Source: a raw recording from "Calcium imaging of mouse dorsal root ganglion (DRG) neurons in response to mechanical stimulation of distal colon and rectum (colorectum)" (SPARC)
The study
The authors image DRGs from T12 to S1, ex vivo and still connected to the distal colon and rectum (colorectum), to characterize how colorectal sensory neurons respond to mechanical and chemical stimuli and where in the ganglia they lie.

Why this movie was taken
It is one recording of many, made to survey ganglia, animals and stimuli; it was not chosen for what it shows and may be uneventful. It films an L5 DRG of a male mouse, 18.7 weeks, zymosan group. VGLUT2 sensory neurons express GCaMP6f (brighter when calcium rises); widefield. Only a small share of a ganglion's neurons serve the colon. The stimulus, read from the file name, is probably graded colorectal distension (15 to 60 mmHg); onset times are not recorded. Top panel: fluorescence as deposited, reduced in size. Bottom: the same field, aligned, showing each spot's rise over baseline relative to its surroundings (black none, white 4%), lightly smoothed; it hides field-wide changes, and focus shifts, movement or debris can light it up; rings or crescents are probably dust. 175 frames, one kept in 12 of 2100, so brief events can be missed. No time stamps (complete recordings of this series last about 30 to 35 s); scale not recorded.

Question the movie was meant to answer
Do any neurons in this ganglion change their calcium signal during the recording, and if so which, when and for how long?

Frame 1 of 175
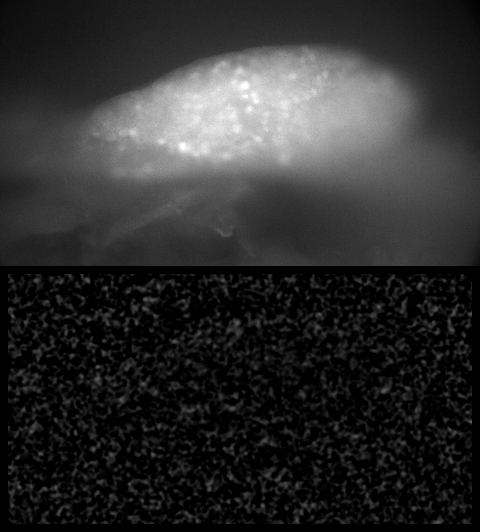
This L5 ganglion holds the cell bodies of sensory neurons whose axons run out to peripheral tissue and in to the spinal cord. Most L5 neurons serve hindlimb and skin. In an earlier mouse study using the same kind of imaging, L6 held about 91% of the responding lumbosacral colorectal afferents and L5 only 0.9%, all of them high-threshold [PMC6513768], so few, if any, cells here are likely to serve the colon. Distension would stretch afferent endings in the gut wall, open mechanosensitive channels and trigger spikes. When those spikes invade the soma, voltage-gated calcium channels open and GCaMP6f brightens, typically rising within a fraction of a second and decaying as calcium is cleared. Graded pressure would therefore test which somata are recruited, and at what threshold. Zymosan is used to make the colorectum hypersensitive [PMC3477568], though one animal cannot show that.

For now the ganglion looks quiet. Packed round somata are resolved across much of it, while one end blurs, probably because it curves out of focus, so responses there could be missed. A few somata stand out, but steady brightness may reflect higher GCaMP expression, resting calcium or depth rather than firing. The rise-over-baseline map shows only faint speckle, similar inside and outside the ganglion, with no soma-sized rise that stands out from noise.

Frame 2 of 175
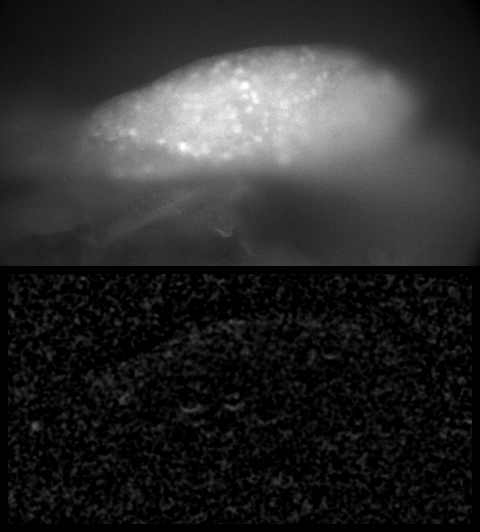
No neuron in the ganglion has clearly raised its calcium over this interval, about a fifth of a second if the recording lasts the usual 30 to 35 s. The resolved somata keep the same relative brightness, and the brightest ones have not gained on their neighbours. The rise map now traces the ganglion's upper margin faintly and shows two thin crescents within it. A firing neuron should fill its whole cell body with GCaMP6f signal, because calcium entering through the membrane spreads through the cytoplasm, so these arcs more likely come from dust or a slight shift of the tissue. One compact spot lies well outside the ganglion, where no cell body is resolved, and is probably noise or debris.

This quiet fits sensory neurons that are mostly silent without input. It cannot tell whether distension has begun, since the few colonic neurons expected here could be unrecruited or out of focus.

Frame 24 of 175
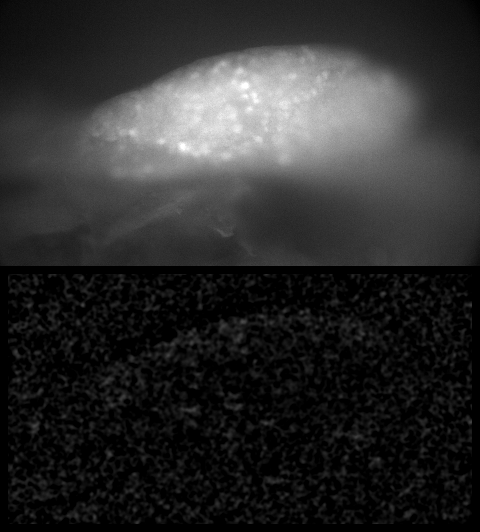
The L5 neurons stay quiet over about four seconds, if the recording runs the usual 30 to 35 s. The resolved somata keep their brightness relative to one another, and none shows a cell-sized rise that holds from one sampled frame to the next. A neuron firing steadily during a held distension would probably stand out here, because somatic calcium builds up with repeated spikes and GCaMP6f takes some tenths of a second to dim. A single spike or short burst could still stay below the noise.

The weak margin signal and the two arcs within the ganglion persist without growing into whole cell bodies, which favours slight tissue movement or dust over calcium entry. The spot outside the ganglion stays in place and dims gradually over the whole interval, where no soma is resolved, so debris now seems likelier than noise. The ganglion itself barely moves. Either distension has not begun, or it has not visibly recruited any in-focus neuron; the frames cannot separate these.

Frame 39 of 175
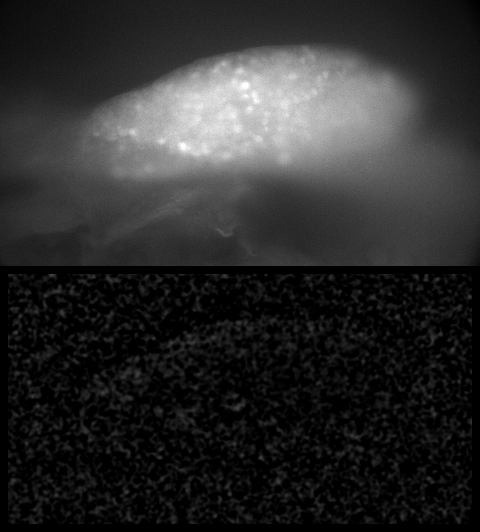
The L5 neurons remain quiet for roughly another three seconds, about seven seconds in if the recording has the usual length. No resolved soma gains brightness on its neighbours or shows a whole-cell rise that holds across samples. The weak signal along the upper margin remains a band spanning many cells, unlike the separate somata expected if individual afferents were recruited. One arc inside the ganglion has faded into a faint patch while the other persists, and neither fills a cell body. The spot outside the ganglion goes on dimming, consistent with debris.

After lying still, the ganglion makes a very slight sideways shift at about frame 32. In other distension recordings of this series, the ganglion is tugged in four growing steps, and in those with similar file names the first begins at about frames 28 to 35. The first, gentlest distension may therefore have started, but the shift is too small to be sure.

In other work, inflammation can make some sensory neurons fire without a stimulus [PMC11017743]. No in-focus neuron here shows such sustained activity, though sparse spikes could go undetected, and the few colonic cells expected may not be among those resolved.

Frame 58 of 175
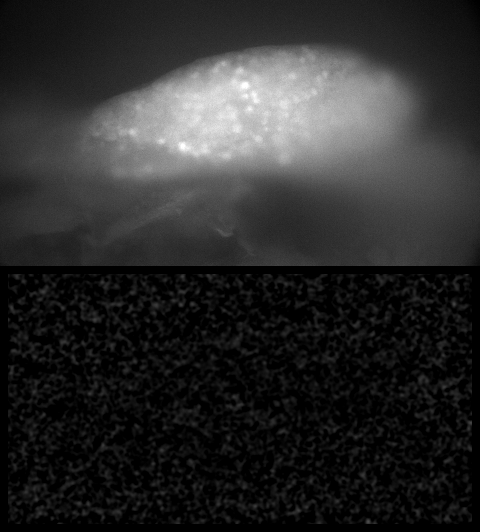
The L5 neurons stay quiet for about another three and a half seconds, to roughly eleven seconds in if the recording has the usual length. No resolved soma brightens relative to its neighbours or holds a cell-sized rise.

What changes is the weak signal along the ganglion's upper margin. It persists through most of the interval, then weakens along its whole length in the last half second or so, and the remaining arc inside the ganglion hardly stands out either. Neurons clearing calcium after firing would more likely dim as separate somata, each at its own pace. A joint loss along an edge better fits slight movement or refocusing of the tissue.

The sideways shift that began at about frame 32 also reverses at about frame 57. Its length, roughly four to five seconds, is that of one pressure step in other distension recordings of this series, so a first step probably came and went. If so, it recruited no resolved neuron visibly, as expected of high-threshold L5 afferents at low pressure. Weak or out-of-focus colonic responses remain possible.

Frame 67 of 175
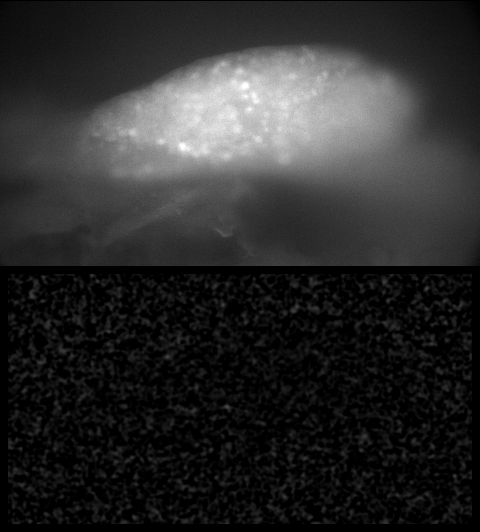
The L5 neurons stay quiet for a little under two more seconds, to roughly thirteen seconds in if the recording has the usual length. No resolved soma gains on its neighbours, and the rise map holds only shifting speckle, weaker over the bright ganglion than beside it, probably because more light means less relative noise. One faint speck now shows among the lower somata, but it is barely above the flicker and does not fill a cell body. It lies on the rim where one of the opening arcs sat, so a trace of that dust ring explains it better than calcium entry.

The margin signal has gone, so that edge artefact no longer competes with weak neuronal rises. The quiet therefore argues somewhat more strongly against sustained firing in the in-focus neurons. If a first, gentle distension has just ended, the ganglion is now between steps; colonic neurons could also lie in the blurred end.

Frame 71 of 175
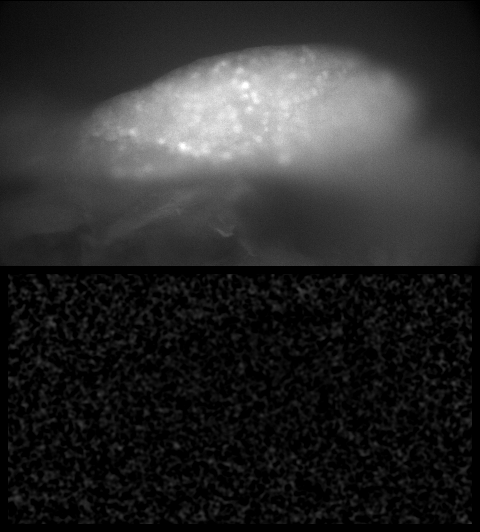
The L5 neurons remain quiet over a little under one more second, to roughly fourteen seconds in if the recording has the usual length. The faint speck among the lower somata fades by the next sample or so. A neuron clearing calcium after a burst of spikes should dim over some tenths of a second and light its whole cell body, so the speck, on the rim of an earlier arc, was most likely a trace of dust or noise, though a single weak spike cannot be excluded.

The ganglion makes another very slight sideways shift at about frame 67, some six to seven seconds after the first. Pressure steps in other distension recordings of this series begin about six seconds apart, so a second distension may have started, though the movement is too small to be sure. No neuronal response accompanies it.

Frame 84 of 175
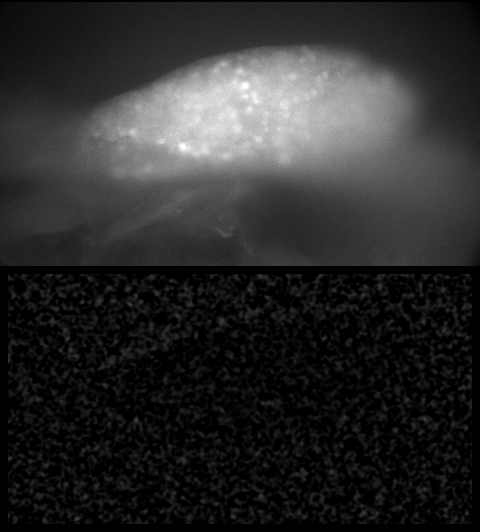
The L5 neurons stay quiet for about another two and a half seconds, to roughly sixteen seconds in if the recording has the usual length. The resolved somata keep their brightness relative to one another, and no cell-sized rise holds across samples.

A very faint band appears along part of the ganglion's upper margin over the last few samples, barely above the speckle, as the image borders change offset. It lies just outside the edge, whereas the opening band lay just inside it, so the ganglion is probably edging past its middle position the other way. It follows the tissue edge rather than filling separate cell bodies, as calcium entry into firing neurons should. This small shift comes where other distension recordings of the series show their second pressure step, so pull from the gut is a plausible cause. If distension is under way, it has not visibly recruited an in-focus neuron.

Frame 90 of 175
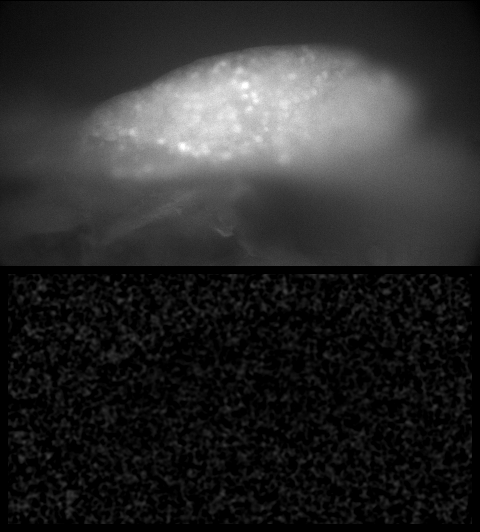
The L5 neurons stay quiet for about another second, to roughly seventeen seconds in if the recording has the usual length, so about half of it has passed without a visible response. No resolved soma gains on its neighbours, and no cell-sized rise persists from sample to sample. The ganglion slips back at about frame 89, and the faint band outside its upper margin weakens with it. Second pressure steps in other distension recordings of the series end at about this time, so this may be the gut relaxing, though the movement is slight.

The speckle stays weaker over the bright ganglion, so a rise of about 3% lasting half a second should show in nearly every resolved neuron, while one of about 1% would usually be lost. Widefield haze from neighbouring and deeper somata dilutes each cell's percentage change. The silence thus argues against strong firing in resolved neurons, not against sparse spikes or weak recruitment.

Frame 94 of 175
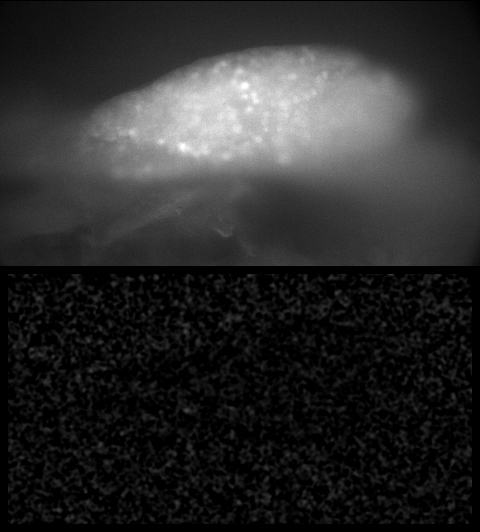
The L5 neurons stay quiet for a little under another second, to roughly eighteen seconds in if the recording has the usual length. The resolved somata keep their relative brightness, and no cell-sized rise persists across samples. One faint speck builds over the last two samples near the brightest of the lower somata. If that neuron had just fired, calcium should spread through its cell body. The speck instead lies beside it, on the lower rim where one of the opening arcs sat, and the ganglion has just shifted back toward its position then. A trace of that dust ring therefore explains it better than a response.

The faint patches along the upper margin have sunk back into the speckle, which fits small tissue movements better than neuronal activity. If the first two pressure steps have passed, neither visibly recruited a resolved neuron.

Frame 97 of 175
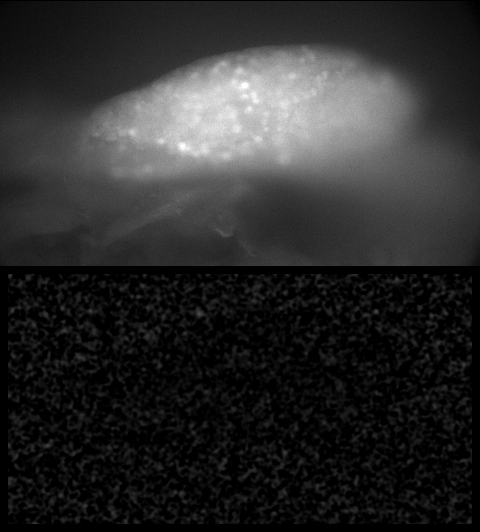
The L5 neurons stay quiet for a little over half a second more, still around eighteen seconds in if the recording has the usual length. The faint speck near the brightest of the lower somata lingers in the next sample and fades over the two after that. Such a fade could fit a neuron clearing calcium after a spike or two, but the speck never filled the cell body and sat on the rim of an earlier arc, while the bright soma itself did not gain on its surroundings. It is probably a trace of dust as the tissue moved slightly.

A new speck in the last sample lies just beyond the ganglion's upper margin, where no soma is resolved, so noise is likelier than calcium entry. The ganglion is close to its middle position, with no tug or response visible.

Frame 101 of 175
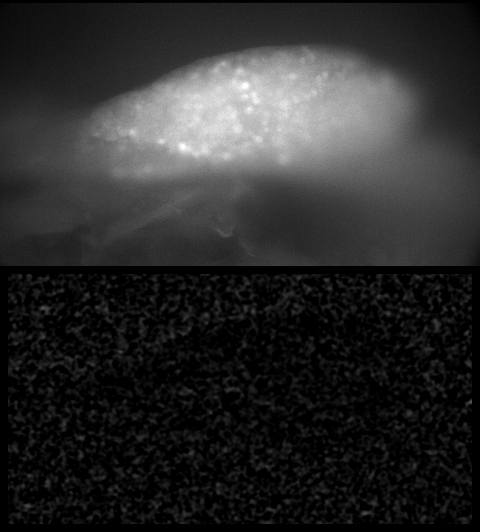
The ganglion is displaced over about half a second, near nineteen seconds in if the recording has the usual length, while its L5 neurons stay quiet. Beginning at about frame 99 the image borders change offset, faint signal gathers just outside part of the upper margin, and a thin arc appears within the ganglion in the last sample. Calcium entering a firing neuron should fill its cell body, whereas this arc has a dark interior. Dust that stays fixed while the ganglion shifts explains both, and rings lie at the same places in recordings of other mice.

The shift is larger than the earlier ones and comes about six seconds after the slight shift near frame 67. Other distension recordings of this series show the same rhythm of growing steps, the third at about frames 92 to 99, so the gut has probably been distended again and is pulling on the nerves. No resolved soma gains on its neighbours as it begins.

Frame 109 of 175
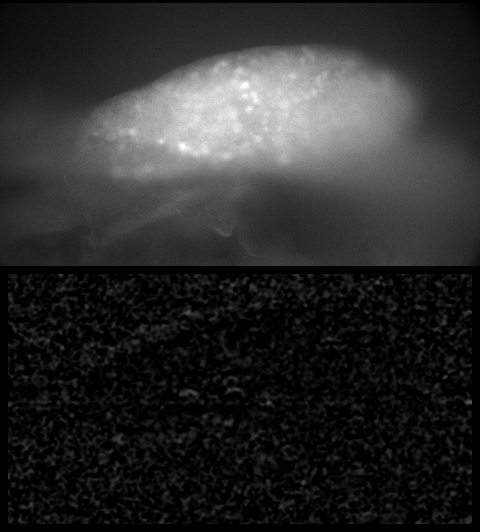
The ganglion is held displaced for about another second and a half, to roughly twenty-one seconds in if the recording has the usual length, and its L5 neurons stay quiet. The upper-margin band strengthens and two arcs within the ganglion become distinct together, then hold. They sit at the same dust rings as the opening arcs but on their opposite rims, and the margin band lies outside the edge rather than inside it. The ganglion has therefore moved past its middle position, away from where it began. Neither arc fills into a cell body, as spreading calcium should.

An abrupt start and steady hold match the pressure steps in other distension recordings of this series, while a shear recording of this same ganglion shows no such displacement. Distension is thus the likeliest cause. One faint speck holds near the lowest row of somata, toward the tapered end. It could be a weak calcium rise or a slight shift at a cell's edge; it is too close to the flicker to count as a response.

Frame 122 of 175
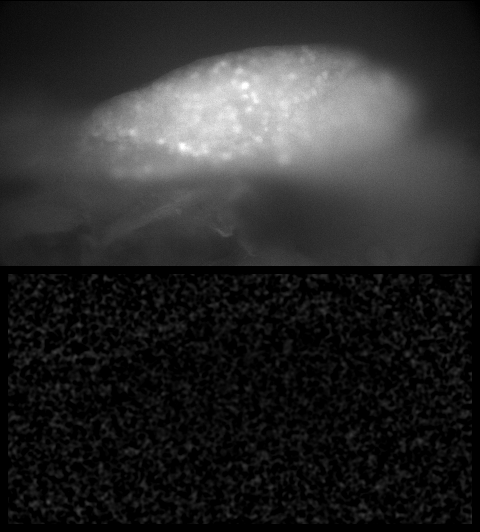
The ganglion stays displaced for most of the next two and a half seconds and then returns within about half a second, near twenty-three seconds in if the recording has the usual length; its L5 neurons stay quiet. The two arcs vanish together, the upper-margin band fades and the image borders slip back. Two neurons clearing calcium would be unlikely to go dark in step with the tissue edge. The faint speck near the lowest row of somata does not grow into a cell body and gives way to a short band along the lower edge, so movement explains it better than calcium entry.

The displacement lasted about four seconds, close to the length of a pressure step in other distension recordings of this series, and its end falls near the ends of their third steps. The gut has probably just been released. No resolved soma rose by even 1% over its surroundings on average during the hold, so if the third step reached this animal, it recruited no neuron clearly.

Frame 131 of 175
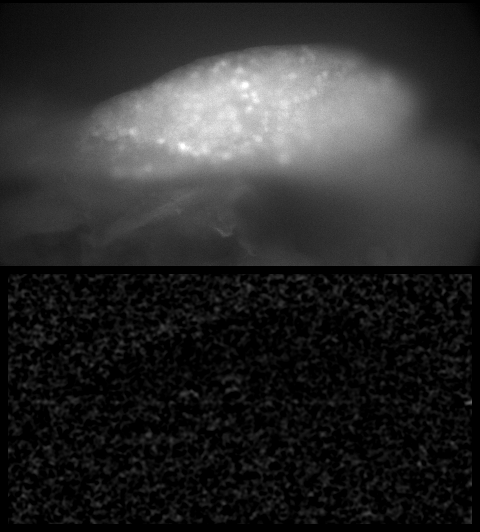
The L5 neurons stay quiet for a little under another two seconds, to roughly twenty-four seconds in if the recording has the usual length. No resolved soma gains on its neighbours, and the rise map is near-plain speckle while the ganglion rests for about a second and a half. The two arcs then reappear together in the last sample, weakly and on the same rims as in the last displacement, along with a bright speck at the edge of the field, far from any soma, as the image borders shift again.

Calcium entry should fill each cell body, and two afferents recruited by the same pressure would be unlikely to light up only as matching arcs. A new tug of the ganglion past fixed dust explains the pattern better. It starts about 32 frames after the previous one, roughly six seconds, which is the spacing of pressure steps in other distension recordings of this series. This is therefore probably the start of the fourth and strongest distension. Weak or out-of-focus responses remain possible.

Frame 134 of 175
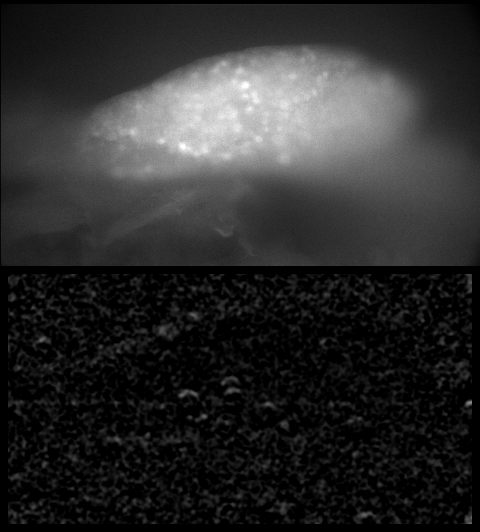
The ganglion is pulled further from its resting position over about half a second, to roughly twenty-five seconds in if the recording has the usual length, with no convincing response from its L5 neurons. The known arcs strengthen, others join them, and patches return outside the upper margin, all beginning within a sample or two. New specks also appear outside the ganglion. So many places changing together, some where no soma is resolved, fits displacement past fixed dust. The image borders shift more than in the previous tug, as expected if the gut is now held at a higher pressure.

Several compact spots deserve watching. They sit over or beside separate somata near the ganglion's lower edge and appear within the same few samples. Afferents recruited by the pressure would also brighten now, so timing alone cannot dismiss them. But several cells gaining by the same one to two percent as the tissue moves is better explained by position or focus. A rise that outlasts the displacement, or decays at its own pace, would make firing more plausible.

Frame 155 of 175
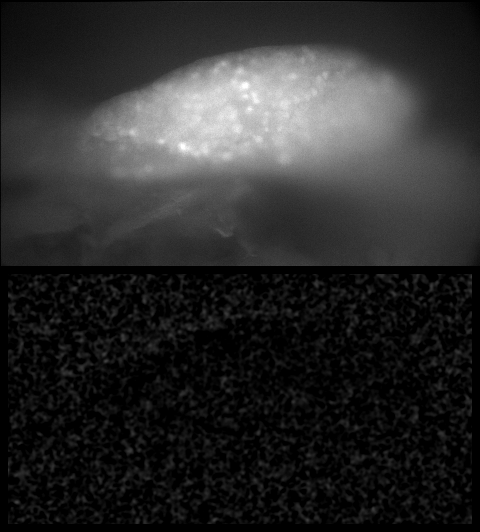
The ganglion is held displaced for about four seconds in all and then moves back, at roughly twenty-nine seconds if the recording has the usual length, still without a convincing response from its L5 neurons. The spots over the lower somata stay near one to one and a half percent, then vanish with the arcs and the lower-edge band within about half a second as the image borders slip back. High-threshold afferents could follow pressure in this way, so matching timing is not proof against firing. Three things are. Several separate somata gain by nearly the same amount, their rise compared with the previous hold scales as the dust's displacement does, and the brightest lower soma does not gain. Responding somata in an L6 recording of this series rose 5 to 16% and faded over a second or more. A small change in position or focus therefore explains the spots best, though a weak response in one cell remains possible.

The length, size and timing of this tug match the last of four pressure steps in other distension recordings, so it was probably the strongest distension.

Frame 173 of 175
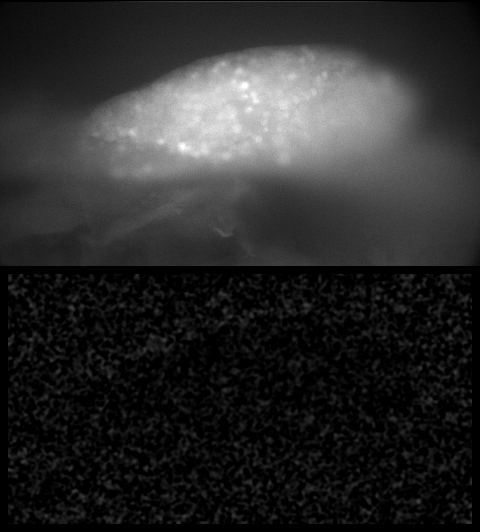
The L5 neurons stay quiet for a little over three more seconds, almost to the end of the recording. No resolved soma gains on its neighbours, and neither the arcs nor the spots over the lower somata return. Only a weak, patchy band lingers outside the upper margin, following the tissue edge rather than separate cell bodies, as if the ganglion had not quite regained its earlier position. No fifth displacement follows, as expected if the four pressure steps are over.

Across the sampled movie, then, no neuron shows a convincing calcium rise. The stepped tugging makes it likely that distension was delivered, yet it drove no strong, sustained firing in the in-focus cells. That fits an L5 ganglion with few colonic afferents, but unreached thresholds or lost nerve conduction would look the same, since a nerve can pull without carrying spikes. Single weak spikes, out-of-focus cells and neurons firing steadily throughout, whose calcium would be absorbed into the baseline, could still be missed. The silence therefore says nothing firm about how zymosan affects colorectal afferents.

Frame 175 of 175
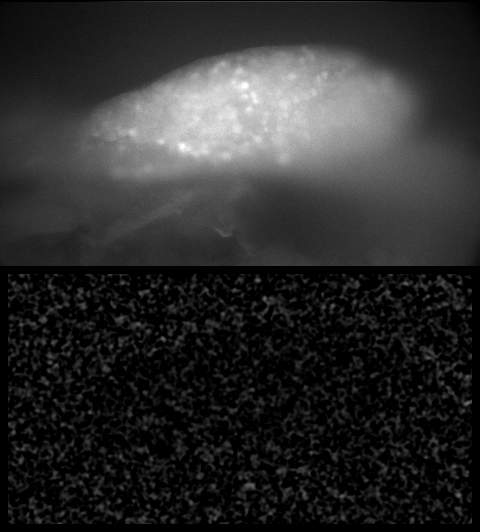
The L5 neurons end the recording as quiet as they began, with no resolved soma gaining on its neighbours over these last few tenths of a second. The speckle strengthens in the final sample, but it does so across the whole field, including places with no cell bodies, and no soma-sized spot emerges. Recruited afferents would brighten as separate, filled cells, so this is noise, perhaps because the smoothing has fewer frames to average at the end. The weak band along the upper margin shows once more, then is lost in that speckle.

For the movie's question, then, no neuron here shows a convincing calcium change, and the arcs, edge bands and lower-soma spots are best explained by movement of the tissue, probably pulled by the distending gut. Strong, lasting recruitment of in-focus cells is unlikely. Weak or out-of-focus responses remain possible, and the pressures themselves are not recorded, so the silence can be tied to probable steps but not to a measured pressure.

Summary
This L5 ganglion holds the cell bodies of sensory neurons that carry signals from the body to the spinal cord; very few probably serve the colorectum (0.9% of the lumbosacral colorectal afferents recorded in an earlier study lay in L5, all high-threshold [PMC6513768]). Distension should stretch their endings in the gut wall, trigger spikes and, as those reach the soma, open calcium channels, so recruited neurons would brighten as separate, filled cells. None did so convincingly. What changed was the ganglion's position. It was clearly displaced twice, over frames 99 to 121 and further over frames 131 to 153, each for about four seconds if the recording has the usual length. Slighter shifts near frames 32 to 57 and 67 to 89 keep the same rhythm. Other distension recordings of this series show four growing steps with nearly the same length and spacing, and a shear recording of this same ganglion shows no such displacement. The gut was therefore probably distended in four steps and tugged the ganglion through its nerves, without visibly recruiting a resolved neuron.

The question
No neuron shows a convincing calcium change, so there is no responding cell or duration to report. The movie answers partly: a brief rise of about 3% should have shown in nearly all of some 177 resolved bright spots, mostly somata, but not a rise of about 1%, an out-of-focus cell, or steady firing absorbed into the baseline. Frames 1, 67 and 175 show the stable somata and mostly featureless rise map. The faint specks at frames 67 and 94 lie on the rims of dust rings. Frames 131 to 155 show arcs, edge bands and several lower-soma spots coming and going together. Those spots gained only one to two percent, scaled with the displacement and vanished with it, so position or focus explains them best, though pressure-locked firing would share that timing and a weak response cannot be excluded. Pressure was not recorded, so the steps are inferred.

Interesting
1. A few somata stay much brighter than their neighbours throughout. They may express more GCaMP6f, hold higher resting calcium, fire steadily or lie nearer the focal plane. The difference is clear, its cause is not. A co-expressed calcium-insensitive marker, focal stacks and block of spikes with tetrodotoxin would separate these.

2. The ganglion's own movement may record the stimulus. Two clear tugs start about 32 frames apart, the second larger, matching the third and fourth steps of other distension recordings; the two earlier ones are barely measurable here. Distension as the cause is likely but inferred. Synchronised pressure and gut video, with the bath flow stopped, would test it, and the tugs could then date stimuli in recordings without a log.

3. Many resolved neurons show no obvious spontaneous activity despite the zymosan treatment. Ongoing firing may be rare, confined to unseen colonic cells or too sparse to detect; confidence is low from one short recording. Longer recordings of traced colonic neurons in treated and control mice, ending with nerve stimulation or high potassium to confirm that cells can respond, would test this.

